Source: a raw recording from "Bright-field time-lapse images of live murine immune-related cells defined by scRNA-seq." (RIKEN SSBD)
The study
The depositors filmed single live mouse cells, isolated them with an automated cell picker and profiled them by single-cell RNA sequencing, which gave each cell its type. One set covers three cell lines (T cell, leukemia, hematopoietic progenitor), the other primary blood mononuclear cells.

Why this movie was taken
It is one of many recordings pairing a cell's live appearance with its sequencing-defined type; it was not chosen for a particular event. This cell was typed as the hematopoietic progenitor line and imaged in a mixture of the three lines (inferred from the file name). Greyscale bright field, Nikon Ti2-E, 20x objective, one focal plane, no fluorescent marker; brightness is optical contrast and depends on focus. There are 30 frames, 1 min apart, 0 to 29 min. The field is 32 x 32 µm, enlarged 4x from 100 x 100 pixels (0.08 µm per pixel as shown), so fine detail is limited. Contrast is fixed; no frames were dropped or averaged. The crop appears re-centred on the cell (inferred), so travel across the dish cannot be read. No treatment or stimulus is recorded; medium, temperature and substrate are unknown.

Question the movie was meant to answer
What do the outline, surface and internal texture of this cell look like over 29 min, and do they change?

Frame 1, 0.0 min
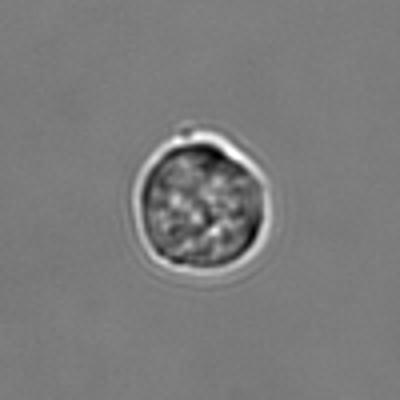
This is a single mouse hematopoietic progenitor-line cell. Such cells generally grow in suspension, with a large nucleus in a thin layer of cytoplasm holding mitochondria, vesicles and ribosomes. Beneath the membrane, a contractile actomyosin cortex works against internal pressure: even tension keeps an unattached cell round, while local weakening or actin assembly lets blebs, ruffles or small protrusions form. Nothing is added here, so the movie probes the cell's own behaviour: how far its surface and contents rearrange over half an hour in a cell whose identity is later read from its RNA.

At the start the cell is rounded and about 11 µm across, with no spread lamella or trailing uropod, so it is neither flattened on the substrate nor polarised for crawling. Its continuous, sharp border suggests an intact membrane, though no viability dye confirms this. The cortex is not perfectly uniform: one shoulder is flattened, even slightly indented, and a submicron knob projects from the surface nearby, probably a small bleb or microvillus-like protrusion, or else attached debris. The coarse mottling inside probably comes from organelles overlying an uneven nucleus; no nuclear boundary can be traced, so cell-cycle stage cannot be judged. There is no cleavage furrow and no apoptotic fragmentation.

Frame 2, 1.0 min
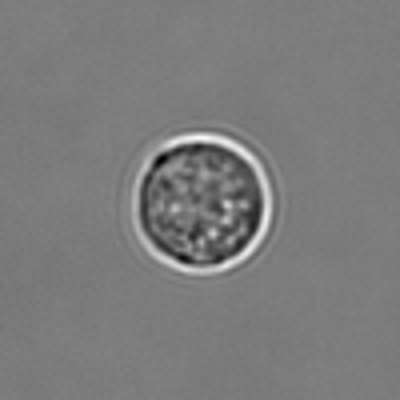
Within a minute the cell has become almost perfectly round: the flattened shoulder has filled out and the knob is gone from the outline, while the diameter stays near 11 µm. The dent was therefore a transient shape and not a fixed defect. The cortex probably evened out its tension there, letting internal pressure push the surface back out. In other animal cells cortical actin turns over within a few tens of seconds (PMC6080608), so one minute is enough. The knob may have been a bleb or protrusion that retracted, or attached material that tilted out of profile or drifted off; its absence does not decide between these.

The granules also look rearranged, with several bright ones now gathered on one side of the cell, yet their overall pattern fits that of a minute ago best after a turn of about 20°. The cell has probably rolled a little. A turn of that size in the image plane would leave both dent and knob on the rim, so it cannot have hidden them; either the surface really changed or the cell also tilted.

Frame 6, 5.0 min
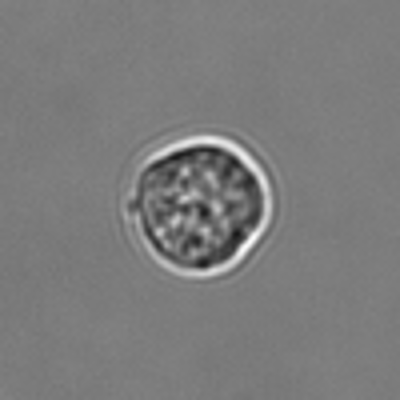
The cell loses its even roundness again, so its cortex is probably still remodelling and had not settled into a stable sphere. The outline stays nearly round at 2 min, flattens along one shoulder at 3 min, and has several flat facets at 4 min. By 5 min one flank remains flattened and the opposite side is slightly dented. The cell stays near 11 µm across, which argues against marked swelling or shrinkage. Local differences in actomyosin tension would produce such shallow facets. Rolling may contribute, but a rigid, faceted cell would be unlikely to look so circular at 1 min.

A submicron knob now projects beside the flattened flank, much as at 0 min. A persistent protrusion or attached debris could have rolled out of view and back, though a new bleb fits too. A tiny speck on the border at 4 min, only about 0.3 µm wide, may be part of it but is too small to identify.

The granules look different every minute, while a dark central patch, perhaps a nuclear fold or overlapping organelles, recurs from 3 to 5 min.

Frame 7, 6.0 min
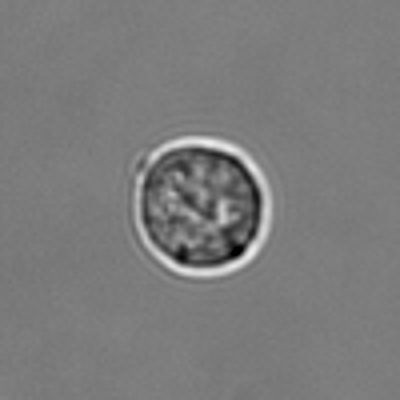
The cell rounds up again while apparently turning as a whole, so cortical relaxation and passive rotation are probably acting together. The flattened flank and opposite dent at 5 min have mostly smoothed out, with diameter still near 11 µm. Turning in the image plane would only carry those facets around the rim, so their loss suggests that cortical tension has evened out, although tilting could also hide them.

The evidence for turning is that the surface knob, now smaller, lies about 35° further round the rim. Two dark bodies just beneath the opposite membrane seem to shift in the same direction, by roughly 15–25°. If they are the same structures, the unequal angles imply some tilt or internal movement as well. A knob carried round with the cell fits a persistent protrusion or attached debris better than repeated new blebs.

The dark central patch is now an oblique streak, possibly a nuclear fold seen from another angle. The dark bodies could be dense vesicles or lipid droplets, but contrast depends on focus.

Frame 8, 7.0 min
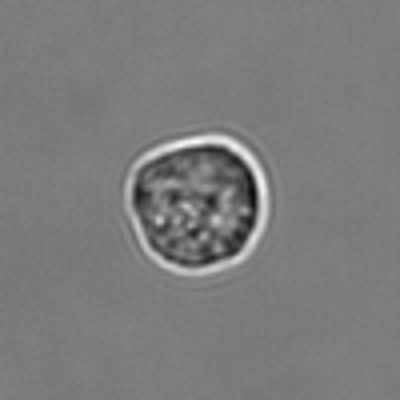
The cell departs from roundness again within a minute, so the smooth outline at 6 min was a brief state and its cortex is still being reshaped. The surface now has blunt corners separated by two flattened flanks and a shallow dent, while the cell remains about 11 µm across. Uneven actomyosin contraction probably flattens some stretches while internal pressure pushes out the more compliant corners. These corners are too broad for discrete blebs, and nothing resembles a lamella or uropod. Rotation could bring a different profile into view, but the repeated switching between round and faceted outlines favours real deformation.

The knob has left the outline, and a blunt corner now lies near its former position. It could have retracted, merged into that bulge, detached or turned out of profile. The two dark bodies beneath the membrane are no longer distinct, and several compact bright granules appear deeper inside. Because focus can reverse granule contrast, this may reflect tilting or vertical movement of vesicles; it does not show that new ones formed.

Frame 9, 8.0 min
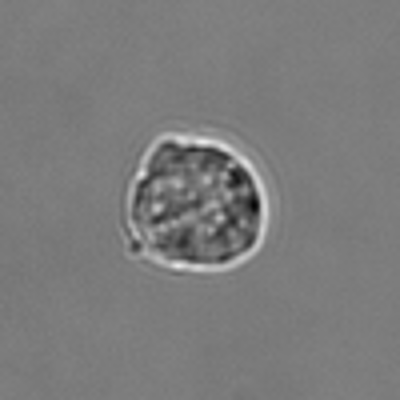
The cell now pushes out a more localised bulge, so its cortex is probably being remodelled unevenly and not just flattened into facets. The bulge is about 4 µm wide and projects roughly 1 µm, with a clear notch on one side and a slighter one on the other, where the surface may be held in. It is closer to a broad bleb than the blunt corners at 7 min: pressure could push membrane out where the cortex is weak or partly detached, though local actin assembly would look similar. The cell has probably tilted as well, since the granules show almost no likeness to those of a minute ago at any angle of turn.

A knob about 1 µm across projects again from the flank, and two dark bodies lie on roughly the opposite side, one beneath the membrane and one deeper. This resembles the arrangement at 6 min only loosely: the knob has moved about 70° round the rim and the dark bodies 20–40° further. One persistent knob that tilted out of profile at 7 min remains the simplest reading, but the dark bodies need not be the same ones. Attached debris and a stable protrusion both remain possible. The main body stays near 11 µm across.

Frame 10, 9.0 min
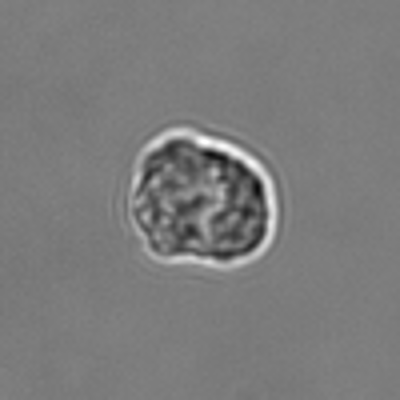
The cell keeps redistributing its surface, probably because cortical tension remains uneven: one bulge spreads as another lobe forms elsewhere. The bulge seen at 8 min has broadened into a rounded shoulder, and the notch on one side has smoothed out. Its other side now runs into a long flattened flank. Across the cell, a low lobe about 4 µm wide has appeared between a small notch and a shallow dent. Granular contents reach into it, so it is not a clear, organelle-free bleb; pressure pushing out between stiffer stretches of cortex would fit. The cell is slightly elongated but still 11–12 µm across, without a sustained front or uropod.

The knob is hidden again, and the new lobe lies close to its former site, as a blunt corner did at 7 min. The lobe may cover or absorb it, or the cell may have tilted. Simple in-plane turning cannot explain the new lobe and flattening, and the extensively rearranged granules suggest tilting or internal movement as well.

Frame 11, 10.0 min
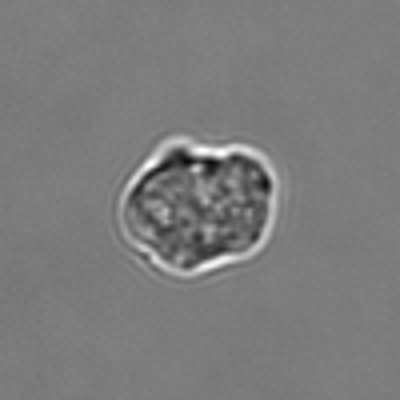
The cell deforms more strongly, as if its cortex were now pulling inward between lobes as well as letting bulges out. The long flank that was flat at 9 min has become a dent about 4–5 µm wide at its mouth and roughly 0.5 µm deep. On one side of it the earlier shoulder has narrowed into a blunt bulge, and on the other a rounded lobe stands out. Local actomyosin contraction, with pressure pushing out the neighbouring surface, would explain this pairing. The cell is now longer in one direction, about 12–13 µm by 11 µm, still without a sustained front or uropod.

Rolling alone is a poor fit: the small notch and a dark body at the rim stay close to their former places, while the low lobe widens and the shallow dent beside it shifts along the edge. The knob does not reappear, although a tiny dark spot at the notch could be part of it. Dark material and one bright granule now lie beneath the new dent, perhaps displaced organelles or a focus effect at the tilted surface.

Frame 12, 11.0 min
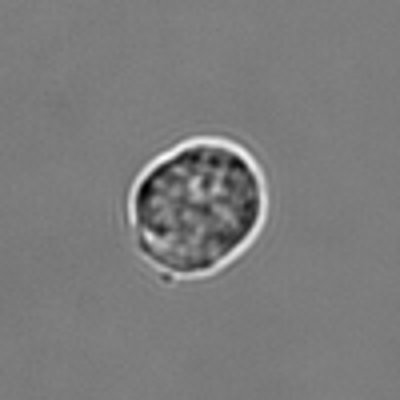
The cell pulls back toward a rounder shape and turns as it does so, so the deep dent and flanking lobes at 10 min were reversible. The dent has shrunk to a slight inflection on one shoulder, and the shallower dent across the cell to a flattened flank. Both remnants, along with a dark body at the rim, lie about 20–30° further round in the same direction, as if the whole cell had turned. Turning cannot fill a dent, so actomyosin contraction there probably relaxed or spread more evenly and pressure pushed the surface out. In other cells bleb retraction takes 1–2 min (PMC4632591), a similar pace. The cell is still oval, shrinking in profile from about 13 × 11 µm to roughly 11–12 × 10 µm; it could have thickened or tilted vertically without losing volume.

A dark knob about 0.7 µm wide now stands outside the membrane, displaced from the tiny spot in the notch by much the same angle. That spot was therefore probably the knob, partly hidden; debris and a stable protrusion remain possible.

Beside it, the border is faint for 4–5 µm, with a bright crescent just inside. This could be membrane beginning to lift off the cortex as a shallow bleb, or a tilted edge out of focus. Nothing spills out, so rupture is not indicated.

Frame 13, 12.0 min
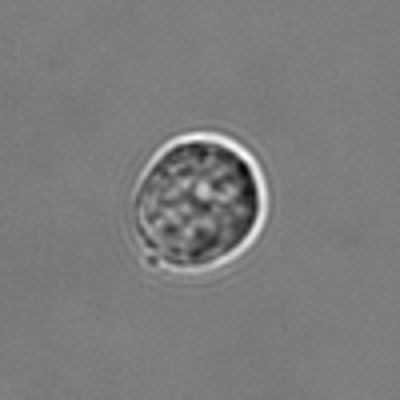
The cell continues toward a sphere without quite reaching it, so its cortical tension has probably evened out further. The shoulder inflection and flattened flank left at 11 min have filled out, but another flank is rather straight and the cell is still slightly oval, about 11 × 10 µm, with no sign of marked swelling.

The faint stretch of border persists, and a thin inner line now runs alongside it, enclosing a narrow dark crescent 4–5 µm long. This could be membrane separated from the cortex, but the crescent does not bulge outward as a growing bleb would. A tilted or overhanging edge is at least as likely, since focus also appears to have changed.

The cell has also turned back. The knob has moved about 15° round the rim, opposite to its shift a minute ago, and now sits at the end of this crescent. The granules keep much of their pattern once a turn of about 20–25° in the same direction is allowed for, so knob and contents probably moved together as one body. This favours a firmly held protrusion or debris, and suggests that passive turning explains much of the apparent rearrangement inside. One bright body about 1 µm wide stands out near the centre.

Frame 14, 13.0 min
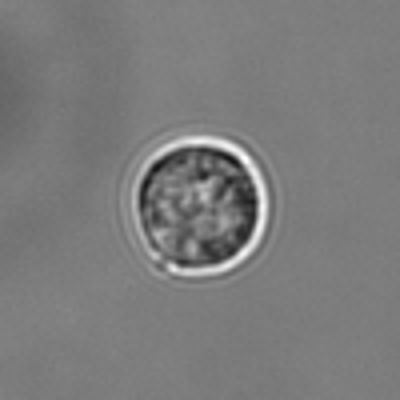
The cell now reaches its roundest shape since 1 min, probably because cortical tension has become nearly uniform and internal pressure is spread evenly. The flank that was straight at 12 min has bowed out. The diameter is close to 11 µm, so the rounding needs no obvious change in volume.

The faint border beside the knob has become continuous, though still thinner than elsewhere, and the inner line and dark crescent have largely faded. A tilted or overhanging edge coming level explains this most simply. A shallow membrane detachment resealing onto the cortex within a minute remains possible, but no bulge was seen to grow or retract. The intact outline again argues against rupture.

The knob remains at the rim, smaller and fainter, within about 10° of its former place, and the granule pattern has likewise turned by only about 5°. It therefore persists through rounding, whether it is a protrusion or debris. The compact bright body near the centre is now a diffuse patch, perhaps a shift in depth. A large out-of-focus body, probably another cell, has come alongside within the last minute, so unattached cells here evidently move relative to one another and passive jostling could help turn this one.

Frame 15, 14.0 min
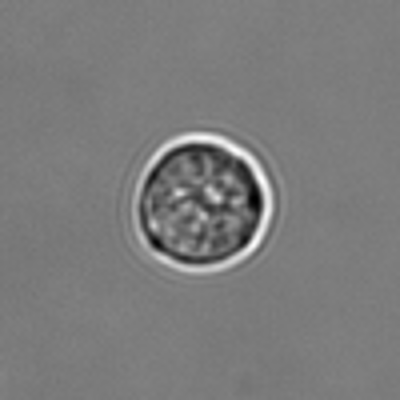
The cell stays close to a sphere, so cortical tension is still nearly even, with only two very shallow inflections in its surface. One lies on a shoulder and one on the flank where the knob sat, with gently rounded surface between them. Locally stronger actomyosin tension could hold these stretches in, but they are only a few hundredths of a micron deep, far weaker than the dent at 10 min. The cell remains about 11 µm across and its border is continuous, with no sign of marked swelling or rupture.

The knob no longer projects. A dark spot now lies just inside the membrane, within about 15–20° of its former place. The granule pattern seems to have turned by about 15° in the same direction, although that match is weak. The spot may be the knob carried round and tilted over the cell's face, or an unrelated organelle. A larger dark body has appeared beneath the other side of the cell. Several compact bright granules stand out near the centre where the texture was diffuse, so tilting or a focus change probably contributes alongside vesicle movement.

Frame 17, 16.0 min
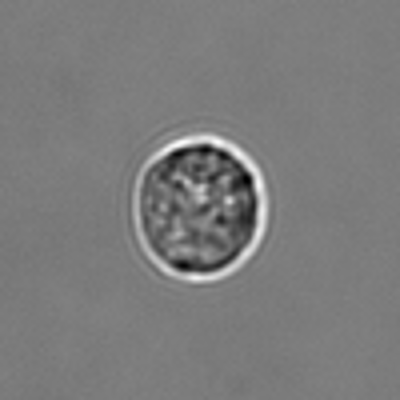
The cell keeps its near-spherical balance for another minute and then loses it, stretching slightly and becoming faceted at one end, probably because cortical tension has become uneven around it. At 15 min it is still about 11 µm across: one old shoulder inflection has filled out while another shoulder flattens a little. By 16 min it measures roughly 12 × 11 µm, with a blunt corner between two flattened flanks at one end and a smoothly rounded opposite end. Local actomyosin contraction could draw in the flanks and push the corner outward. There is no lamella, uropod or cleavage furrow to suggest sustained polarity or division.

Two dark bodies beneath the membrane now lie about 30° further round in the same direction, and most of the shift seen in the clearer one comes in the last minute. The granules turn with them, by about 35–40° in that minute, so the cell has probably rotated as a whole. Turning in the image plane cannot lengthen it, so deformation or tilting must contribute. The knob still does not project; the smaller dark body could be it, hidden against the cell.

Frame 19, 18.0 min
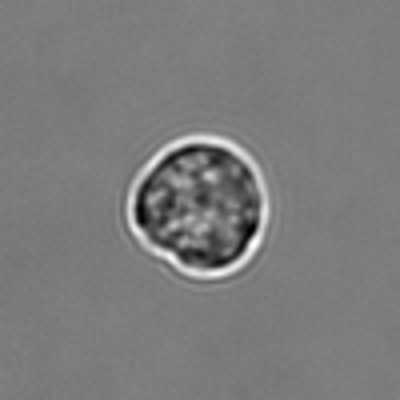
The cell deforms again and may have turned sharply, with local contraction probably deepening one side of an existing shape. At 17 min it shortens to about 11 µm, and the blunt corner becomes a clearer peak, with one straight flank and one slightly indented flank. By 18 min that end is smoothly rounded, and a corner with dark material beneath it lies roughly a quarter turn round the rim. It again separates a straight flank from a drawn-in one, and a dark body opposite shifts about 70° in the same direction. This continues the turning direction inferred at 16 min, but one-minute sampling cannot exclude the old corner relaxing while a new one forms.

Turning alone cannot explain the drawn-in flank, now flattened for about 4 µm and ending in a small notch beside a rounded lobe. Local actomyosin tension, with pressure pushing out the lobe, would fit. The granules are too rearranged to confirm rotation, and no knob projects.

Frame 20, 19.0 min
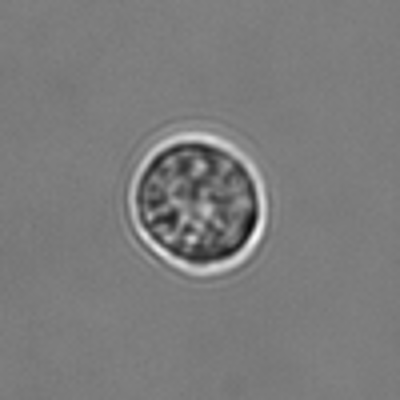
The cell relaxes toward a sphere again, probably because the local tension that drew in its flank has eased, letting internal pressure push the surface back out. The notch has filled out within a minute and the lobe beside it has merged into a blunt corner, while the flank between them is still nearly straight for about 4–5 µm. Recovery is therefore incomplete. The cell stays near 11 µm across, with a continuous border.

The dark body on the side away from the straightened flank stays within about 10° of its former place, as does the flank itself. The cell has therefore turned little in the image plane, so in-plane turning does not explain the lost notch and the fast turning suspected at 18 min has not continued.

Dark material beneath the opposite corner is gone, and a dark wedge now lies deeper inside among sharper granules. Organelles may have moved inward, but a slight tilt or focus change could produce the same pattern. No knob projects.

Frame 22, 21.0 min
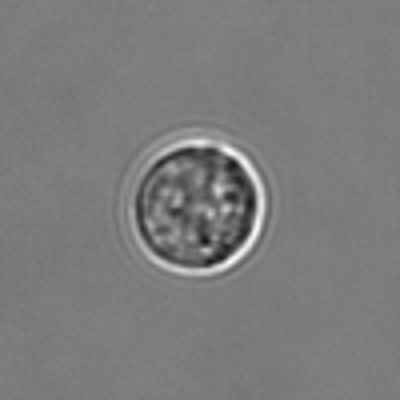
The cell trades one uneven patch for another and then rounds up again, probably because cortical tension is redistributed around it. By 20 min the straight flank left at 19 min has bowed out, completing its recovery, while the opposite shoulder has flattened and drawn in slightly over about 4–5 µm. Beside that shoulder a low, broad lobe pushes out. Local actomyosin contraction, with pressure displacing the neighbouring surface, would explain the pair. Turning is hard to judge here: a dark body lies beneath the lobe at almost the same place on the rim as at 19 min, which suggests little turn, yet the granules fit slightly better than chance after a turn of about 70°, which would also bring the blunt corner of 19 min to the lobe. The lobe may therefore be an old corner carried round.

By 21 min the lobe has flattened back and the cell is nearly circular, still about 11 µm across, with only a tiny notch and a slightly flattened stretch. The granules suggest a further turn of about 20°, which would carry the flattened shoulder toward this notch. The large dark body is no longer distinct, and smaller dark spots lie along that side and deeper inside. The cell may have tilted, or its organelles may have dispersed; a focus change could look similar. No knob projects.

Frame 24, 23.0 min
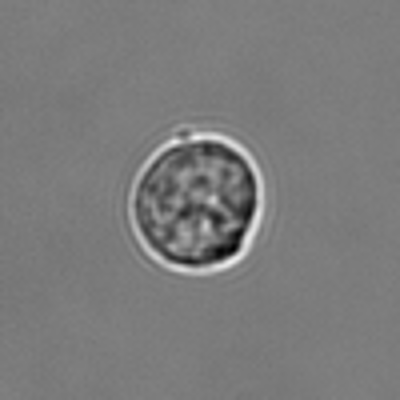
The cell draws in a local stretch of its surface again, and its long-hidden knob reappears, so cortical deformation and tilting of the whole cell are probably both at work. By 22 min the near-circular outline of 21 min has become faceted, with a flattened end, a straighter flank and a narrower opposite end. By 23 min the flattened end has rounded out, while a flank about 4 µm long bends slightly inward and meets a blunt corner at a small notch. Local actomyosin tension, with pressure holding the corner out, would fit. The cell stays about 11–11.5 µm across, with a continuous border.

The granules keep part of their pattern over these two minutes and turn slowly in one direction, about 15° and then 10°. Such a small turn in the image plane would not carry the inward bend or the knob into view, so the bend is probably real deformation.

The knob, about 1 µm wide, projects for the first time since 13 min. Dark material again lies roughly opposite it, as at 6 and 8 min, but here it fills the folded corner and is weak evidence of identity. One persistent knob tilted back into profile, whether protrusion or attached debris, is plausible; a new bleb or newly caught particle remains possible.

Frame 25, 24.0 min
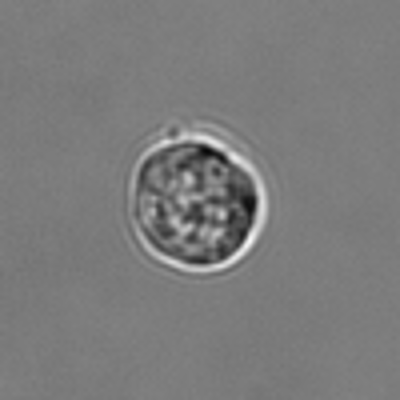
The cell moves its drawn-in patch to another part of its surface within a minute, probably because contractile tension eased in one stretch of cortex and rose in another. The flank that bent inward at 23 min has bowed out again and its notch has gone, while a shoulder nearer the knob now carries a shallow dent. The opposite flank has straightened somewhat, and the cell stays near 11 µm across.

The knob moves only about 10° round the rim and stands slightly further out, whereas the dent lies more than 90° from the old notch. Turning in the image plane therefore cannot have carried the dent there, though tilting may contribute. The knob's persistence in profile slightly favours a stable attachment.

Dark material again lies beside the dent, as at 23 min, so some of the dark bodies I used to infer turning may partly reflect light bending at a folded edge and not fixed organelles. The border opposite is faint with a thin inner line, as at 12 min; a tilted edge again seems likelier than detaching membrane.

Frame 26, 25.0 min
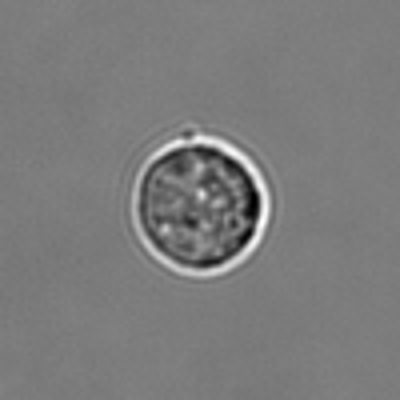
The cell returns to a near-sphere within a minute, probably because the contractile tension behind the dent at 24 min relaxed and pressure pushed that stretch of cortex back out. The dented shoulder is now convex and the straightened opposite flank has bowed out, while the diameter stays near 11 µm. As after the deeper dent at 10 min, the recovery is quick and needs no obvious volume change.

The knob shifts only about 10° round the rim, and the dark body on the neighbouring flank hardly moves, so in-plane turning did not remove the dent. The thick dark wedge beside the dent has thinned to a narrow band, strengthening the idea that it was partly light bent by the folded edge.

The formerly faint border is now distinct and continuous, again favouring a tilted edge over detaching membrane. Fewer compact bright granules stand out inside; organelles may have moved, but the more even, broader rim suggests that focal depth changed too.

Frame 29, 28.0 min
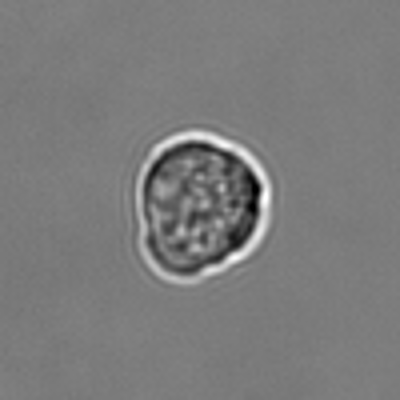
The cell rocks back and forth while its cortex tightens unevenly, ending in one of its more irregular shapes. At 26 min it flattens beside the knob and along the next flank. The knob and the dark body under the membrane then shift together, roughly 20° one way by 26 min and about 40–50° back by 27 min. This joint movement suggests that much of the cell turns as a unit. It also suggests that the dark body is partly a real structure, although it thickens beside a new notch at 27 min, where edge optics may contribute.

By 28 min a broad lobe about 5–6 µm wide protrudes between a small notch and a shallowly indented flank, stretching the cell to roughly 12 × 11 µm. Actomyosin tension probably draws in its borders while pressure pushes the lobe out. Granules reach into it, so it is not a clear, organelle-free bleb. Rocking alone cannot create this lobe. The knob is hidden again, probably by tilting, though detachment remains possible.

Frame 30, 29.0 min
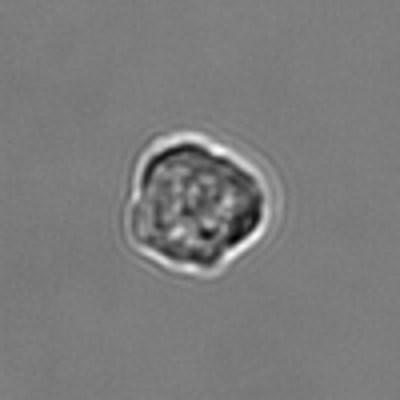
The cell turns as a unit while its cortex folds into several facets, so this last minute combines rotation with real deformation. The dark body beneath the membrane and the notch across the cell both shift about 30° round the rim in the same direction. The broad lobe of 28 min therefore probably moved with them, but it has also been reshaped: a straight flank now cuts off much of it, leaving a bulge about 4 µm wide. A sharper notch on the opposite shoulder and a new blunt corner cannot come from in-plane turning, so actomyosin tension has probably risen at several places at once.

The remaining bulge is paler, with a faint border and an inner line, so it could be a bleb lifting off the cortex; a tilted edge remains possible. No knob projects.

Over 29 min the cell repeatedly deformed and rounded up at about 10–13 µm, without sustained polarity, division or visible rupture. The recurrent reshaping suggests an active cortex.

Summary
This rounded hematopoietic progenitor-line cell probably has its shape set by a contractile actomyosin cortex, which draws in stretches of surface while internal pressure pushes out softer ones. Neither actin nor pressure was measured. The cell alternated between near-spheres and irregular shapes. It began with an indented shoulder, rounded by 1 min, became faceted by 4–5 min and bulged at 8 min. At 10 min a dent about 0.5 µm deep lay between two lobes; the cell was still oval at 11–12 min and nearly circular from 13 to 15 min. Weaker corners and drawn-in flanks followed from 16 to 20 min, with rounding at 21 min and shallow facets at 22–23 min. A dent at 24 min was gone by 25 min, and a broad lobe at 28 min was reshaped into facets at 29 min. The cell also turned and tilted, so some changes reflect a new view. It showed no sustained polarity, division or visible rupture.

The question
The movie answers this clearly for outline, partly for surface and poorly for internal texture. The outline changes repeatedly and reversibly at about 10–13 µm across: it is nearly circular at 1, 13–15, 21 and 25 min and distinctly deformed at 8–11, 18, 28 and 29 min. The surface carries blunt lobes, notches and dents, and a knob of roughly 0.5–1 µm is seen intermittently (0, 5–6, 8, 11–13 and 23–27 min). The interior stays coarsely granular. Its pattern is often lost between frames, but in some minutes (11–13, 15–16 and 21–23 min) much of the change is a turn of a partly preserved pattern; one focal plane cannot separate the rest from tilting or focus change. The nucleus cannot be outlined. One cell cannot show what is typical of its line, although two other cells of this line in the same dataset also deform and become nearly round.

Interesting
1. The cell lost its shape and recovered it several times; shallow dents filled within about a minute, while full rounding after the deepest took three. This could mean fluctuating cortical contractility; I am fairly sure of real deformation, unsure of its cause, and see too few cycles to claim a rhythm. Faster imaging with an F-actin or myosin reporter, with and without blebbistatin or a ROCK inhibitor, would test it.

2. A knob came and went, and from 23 to 27 min it stayed in profile through reshaping. It may be one stable protrusion, a bound vesicle or debris; I am moderately confident that it is one object. A membrane dye, high-resolution z-stacks and gentle washing would distinguish these.

3. The cell turned to and fro as a body: the knob moved one way and back at 10–12 min, with the granules joining the return, and the knob and a dark body beneath the membrane did so at 25–27 min. Granules alone show turns at 15–16 and 21–23 min. I am moderately confident of the turning; whether it is passive rocking in the medium or driven by shape change is unknown. Tracking nuclear and lipid-droplet dyes in 3D, with beads reporting flow and fixed cells as controls, would test this.

